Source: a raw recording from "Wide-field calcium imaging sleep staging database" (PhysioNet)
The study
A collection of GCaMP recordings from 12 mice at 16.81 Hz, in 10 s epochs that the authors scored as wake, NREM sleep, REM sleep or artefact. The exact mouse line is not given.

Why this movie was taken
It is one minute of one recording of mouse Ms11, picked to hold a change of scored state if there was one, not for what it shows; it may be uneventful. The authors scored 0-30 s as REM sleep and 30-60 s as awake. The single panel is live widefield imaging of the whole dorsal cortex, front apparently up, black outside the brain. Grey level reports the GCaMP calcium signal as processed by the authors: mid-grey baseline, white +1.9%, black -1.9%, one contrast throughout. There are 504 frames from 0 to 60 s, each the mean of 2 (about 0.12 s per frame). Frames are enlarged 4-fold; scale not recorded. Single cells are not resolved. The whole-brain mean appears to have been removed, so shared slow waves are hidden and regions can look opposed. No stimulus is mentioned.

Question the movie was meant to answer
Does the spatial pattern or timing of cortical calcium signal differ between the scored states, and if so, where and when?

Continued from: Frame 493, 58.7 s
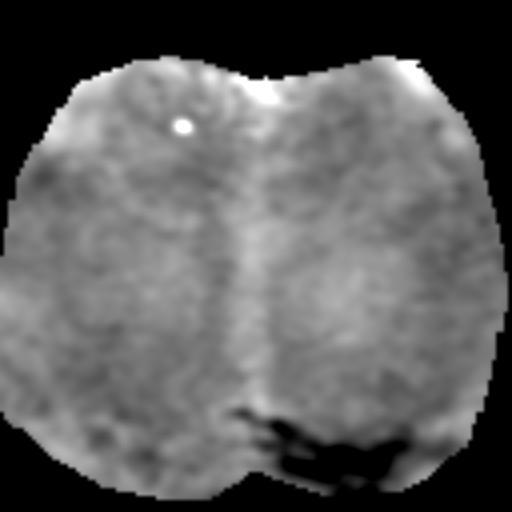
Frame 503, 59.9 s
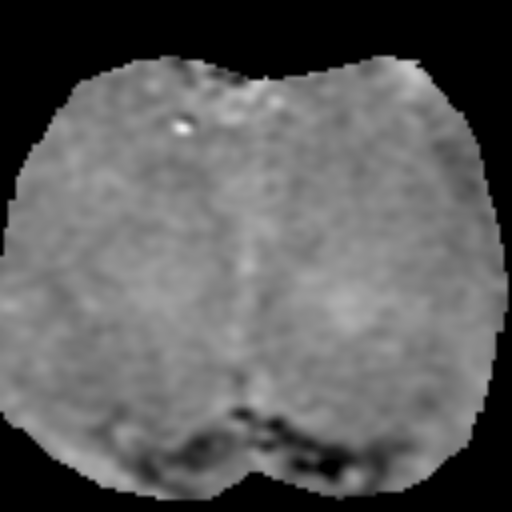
The superior sagittal sinus region completes another surge in scored wake and then quietens. Its line peaks at 59.0-59.2 s from frontal midline to confluence, narrows by 59.3 s and has nearly gone by 59.9 s. A brief fall in absorbing blood followed by refilling, or brain movement, would fit. The narrowing at high signal weakens the retrosplenial contribution I allowed at 58.7 s. The posterior margin in the frontal spot's hemisphere rises at 59.0 s, then darkens by 59.5 s, while the frontal spot turns dark and back to high, again favouring displacement. Lateral frontal cortex there brightens by up to 1.6% and fades with the surge, so movement remains likelier than orofacial firing.

Parietal cortex in the hemisphere without the spot stays about 0.3% above the mean apart from one momentary dip at 59.0 s, supporting weak local drive, but parietal cortex opposite falls to about 0.5% below at that moment and climbs back as the surge ends, a swing likely to be mechanical or vascular.

The minute ends nearly flat. The REM-like front-low, back-high balance outlasted the scored awakening, disappeared with its rapid flicker after 42 s and briefly reversed. With one transition and strong vascular or movement signals, that cannot define a wake signature.

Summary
Dorsal cortical networks shift their regional balance as thalamic, corticocortical, callosal and neuromodulatory drive changes. Firing admits calcium, and GCaMP reports it, blurred by indicator decay and probably blood volume. Throughout scored REM, parietal, lateral and anterior visual cortex stood above frontal and midline cortex in both hemispheres. This balance weakened at 17-20 s and near 23 s, and its strength flickered several times a second, both hemispheres together and opposite to the midline. From about 24 s it drifted toward a lateral band and a posterior-lateral visual patch, mainly in one hemisphere.

The pattern crossed the scored awakening almost unchanged and strengthened from 33.5 s as movement signs appeared. Visual and lateral cortex stood above the mean while medial sensorimotor and lateral frontal cortex fell below it. It held a plateau to about 40 s, with the patch near 1.5%, then faded; the patch had lost half its rise by 41.2 s and reached baseline near 49 s. The flicker collapsed after 42 s, and the balance was shallowly reversed from about 50 s. From 54.5 s, movement and venous sinus changes probably dominated, with weak parietal rises among them.

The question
The movie answers partly. Both pattern and timing differ between REM and later wake, but neither changes at 30 s. Spatially, the front-low, back-high balance lasts through REM and is strongest in early wake (34-40 s), fades at 40-49 s and is reversed at 50-54 s. In timing, one bilateral map, posterior-lateral cortex against the midline, carries about 37-51% of the fast fluctuation in REM and about 31% at 34-42 s. By 42-50 s that flicker has dropped to about a third and the map no longer dominates. REM and early wake therefore resemble each other, and the clearest change comes 10-20 s after the scored awakening. In scored wake in other recordings of this mouse, the early-wake map appears with the opposite sign at times, and some joint flicker occurs in wake and NREM, so neither feature is unique to a state. The REM front-back balance was not shared by the REM recordings checked in two other mice. Mean removal, vascular signals and a single transition prevent a clear state signature.

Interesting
First, the rapid bilateral flicker persisted about 12 s into scored wake and was lost while the slow pattern faded. It may be a shared thalamic or corticocortical drive; theta and breathing-linked rhythms both reach neocortex in REM (PMC5915406), but the frame rate cannot identify either, and blood pulsation is possible. Confidence that the change happened is fairly high, and low for its cause. Faster imaging with EEG, breathing and pulse would test it.

Second, a compact visual patch in one hemisphere climbed from about 24 s, peaked near 37 s and decayed over about 12 s, while the nearby venous margin changed independently. It may be a higher visual area with sustained drive. Its smooth rise and fall around waking also suits blood volume, since arterioles dilate in REM and constrict within seconds of waking (PMC7758068). I am moderately confident it is separate from the margin, but not that it is neuronal. Retinotopic mapping, haemodynamic correction and local electrodes would help.

Third, the superior sagittal sinus region surged repeatedly at 54.9-59.3 s, sometimes opposite to the posterior sinuses. Waking movement may redistribute venous blood or displace the brain; in other mice, large midline draining veins lose blood early in locomotion (PMC11931294). I am fairly confident it is non-neuronal, but not which. Reflectance imaging, motion tracking and calcium-independent fluorescence would separate these.

